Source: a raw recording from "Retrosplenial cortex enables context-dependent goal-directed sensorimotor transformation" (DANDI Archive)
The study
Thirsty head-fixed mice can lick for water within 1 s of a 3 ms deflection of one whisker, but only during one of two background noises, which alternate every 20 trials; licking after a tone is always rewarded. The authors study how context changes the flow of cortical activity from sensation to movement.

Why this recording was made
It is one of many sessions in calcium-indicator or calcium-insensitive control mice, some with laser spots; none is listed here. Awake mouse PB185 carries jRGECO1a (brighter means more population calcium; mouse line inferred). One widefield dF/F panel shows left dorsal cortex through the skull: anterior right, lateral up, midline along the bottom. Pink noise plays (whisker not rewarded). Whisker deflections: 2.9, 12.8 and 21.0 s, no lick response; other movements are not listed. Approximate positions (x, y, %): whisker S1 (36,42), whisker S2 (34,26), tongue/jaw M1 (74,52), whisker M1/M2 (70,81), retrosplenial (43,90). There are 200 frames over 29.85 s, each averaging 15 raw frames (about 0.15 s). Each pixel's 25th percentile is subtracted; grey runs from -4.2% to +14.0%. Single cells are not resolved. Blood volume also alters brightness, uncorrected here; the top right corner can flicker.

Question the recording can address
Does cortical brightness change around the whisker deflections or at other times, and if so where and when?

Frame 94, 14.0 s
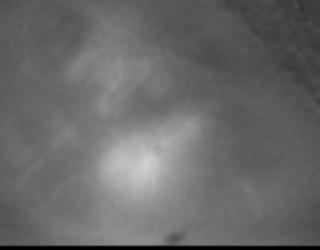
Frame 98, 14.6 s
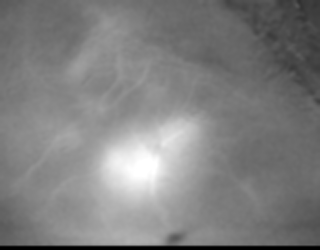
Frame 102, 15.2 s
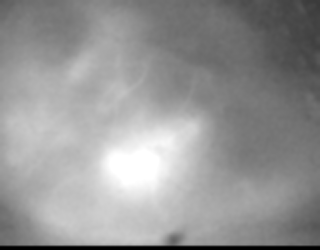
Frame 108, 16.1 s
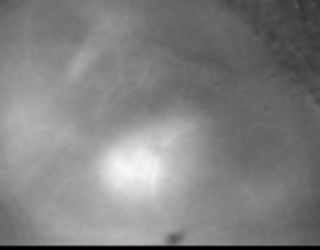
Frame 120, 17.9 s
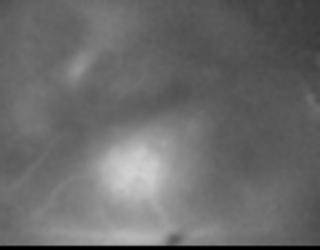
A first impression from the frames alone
Medial sensorimotor cortex surges three times in fixed territory for over 4 s, starting 0.7 s after an unrewarded whisker deflection. Frames show the largest positive event of the clip: it is clear by 13.5 s, reaches the display ceiling from 14.6 s, surges near 15.2 and 16.6 s, and collapses in place by 18.3 s. The two lobes change partly independently and do not travel. It is far too long and too medial for direct whisker input. A weaker activation of much the same territory at 2.4-2.7 s came before a deflection, so a spontaneous cause is plausible. Inference: bouts of limb or postural movement with feedback, perhaps grooming, bracing or a startle-like adjustment. It was the only one of three deflections followed by such an event, so the trigger is open.

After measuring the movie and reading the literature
Limb-area brain activity surges without a lick
For almost five seconds one fixed patch of the mouse's cortex, in the expected position of the fore- and hindlimb areas, lit up strongly although the mouse did not lick; body movement is the likely but untested cause, and the same patch lit up, often more briefly, in four other calcium movies.

What could not be tested comes first: no body or paw recording is available, so movement is inferred, not seen. The only videography is of the face.

After the second of three unrewarded whisker deflections, a fixed patch medial to whisker S1 brightened far above everything else in the clip. Its signal went from about 1-2% to at least 12.7% at 15.45 s and exceeded the rest of the brain for 4.8 s from 13.5 s. The core did not travel. The rest of the brain rose too, to nearly 7%.

Several details soften. In pixels that never reach the display ceiling there are two clear maxima, not three. The two lobes mostly move together (r=0.76), and a small lobe excess is already present in the frame that contains the deflection.

The territory lights up again in all four other jRGECO1a clips. With the main clip that is 5 of 5 clips, three mice, and 17 of 19 bouts peak inside the lobe mask. Bouts were picked by lobe excess, so that count is partly circular; moving the same-shaped mask elsewhere gave less bout time except at a 10-pixel neighbour, and nearby masks came close. In one tdTomato clip from one mouse no bout passed either threshold (1.5% or z=4). Blood contributes, as vessel contrast follows the lobe signal (r=0.75), but is a poor sole cause of a 12% local rise.

By the paper's coordinates, forepaw S1 falls at the base of the anterior lobe, and the posterior lobe sits where hindlimb and trunk S1 are expected. That is inference, not a touch map.

The best reading, about 75% likely, is limb or postural movement with feedback. Limb S1 is the best cortical indicator of moving versus resting (PMC10986998), and limb/trunk cortex rises in a related whisker-lick task (PMC8285666). Whether the deflection triggered it is open: 5 of 17 bout starts follow a task event within 1 s (p=0.022), but 3 of 10 (p=0.078) without the rewarded clip, and 12 of 17 start elsewhere.

The source paper, as far as I read it, averages trials and tracks only the face. The event is real and ordinary in kind. Its use is as a caution: a trial scored 'no lick' can hold a large, seconds-long cortical event, probably motor.

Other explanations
(1) Blood volume or motion artefact alone, about 6%. For: no haemodynamic correction; large-vessel contrast follows the lobe signal (r=0.75). Against: 12% local rise against a tdTomato lobe maximum of about 1.1%, no matching map and max z 3.3 versus 6.1-9.3 in jRGECO1a clips. Only 1 control clip from 1 mouse, whose limb movements are unknown, so not closed.
(2) Direct or late whisker response, about 4%. For: begins within 0.7 s of a deflection. Against: too medial, 4.8 s long, 1 of 3 deflections.
(3) A stimulus-triggered movement (a sub-case of the best explanation; this event about 45%). For: 5 of 17 bout starts in four continuous clips fall within 1 s of a task event (null 1.8, circular-shift p=0.022; p 0.007-0.022 over four thresholds). Dropping the rewarded-lick clip leaves 3 of 10, p=0.078, and p 0.019-0.078 over thresholds. Whole-body twitches follow sounds (PMC13326863). Against: 12 of 17 start elsewhere; one hit (14.4 s) peaks outside the lobes; few bouts, four clips, thresholds mine.
(4) Limb-cortex activity without movement, about 10%, including internally generated or seizure-like activity. No spread beyond a fixed territory and no sharp spiking at 0.15 s, but averaging would hide spikes. Cannot be excluded without video.
(5) A general arousal/orofacial rise seen most strongly here, about 5%: lobe and rest-of-brain traces correlate at 0.72-0.95 in every jRGECO1a clip; the local excess argues against it being the whole story.

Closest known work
Nearest: PMC10986998 (opened in part): widefield calcium; forelimb and hindlimb somatosensory areas carry the most information separating moving from resting mice. Same: territory, link to movement state. Differs: locomotion with measured speed, decoding. Left as new: only this instance, a seconds-long bout in a no-lick trial of this task, with movement unverified.
PMC8285666 (opened in part): widefield RCaMP, whisker-to-lick task with delay; rise towards the go cue includes PPC and limb/trunk areas; tdTomato changes smaller. Same: red indicator, tdTomato control, whisker-to-lick task, limb/trunk cortex. Differs: hit-trial averages.
PMC13326863 (opened in part): spontaneous and sound-evoked whisking with whole-body twitches; differs: auditory cortex, brief events.
PMC10097678 (opened in part): passive forelimb movement activates forelimb S1 and M1; differs: imposed, forelimb only.
PMC10120783 (opened in part): spontaneous versus motorised walking, limb-related M1/S1 nodes; differs: functional connectivity.
PMC7179949 (opened in part): a widefield component spanning lower- and upper-limb S1; methods paper.
PMC9671502 (opened in part): many spontaneous paw movements in head-fixed mice; no limb-area event in the passages read.

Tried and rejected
Lobe independence: r=0.76 after removing the rest of brain. Three surges: two maxima stand clear of noise. Binomial event-locking test (5 of 17, p=0.03) replaced by circular shifts over four thresholds: weakly positive, not relied on for cause. Fixed 1.5% threshold might have favoured the calcium clips over tdTomato: rescaled to each clip's noise, the difference stays (0 bouts above z=4 against 1-7), though tdTomato has one above z=3 and the main clip also only one. The 14.4 s bout after the unlicked tone, used as support in my first version, peaks medially outside the lobes and is withdrawn; the later 15.6 s bout peaks inside. First registration attempt failed, repeated with wide scatter. Top-right flicker ROI changed <0.5%, uninformative, though texture there is visibly altered during the event. Leading component versus lobe mask: 0.43-0.68 in five jRGECO1a clips, 0.21 in tdTomato, supportive, not specific.

Processing: could it have produced the event? Averaging 15 raw frames smooths time by 0.15 s and hides order and spikes but cannot create a 4.8 s local rise. The 25th-percentile baseline sets the zero of each pixel and slow drift lowers the late clip, but cannot create a step and collapse in place. Clipping hides the peak shape. The excerpt is a selected 30 s, so frequency across the session is unknown.

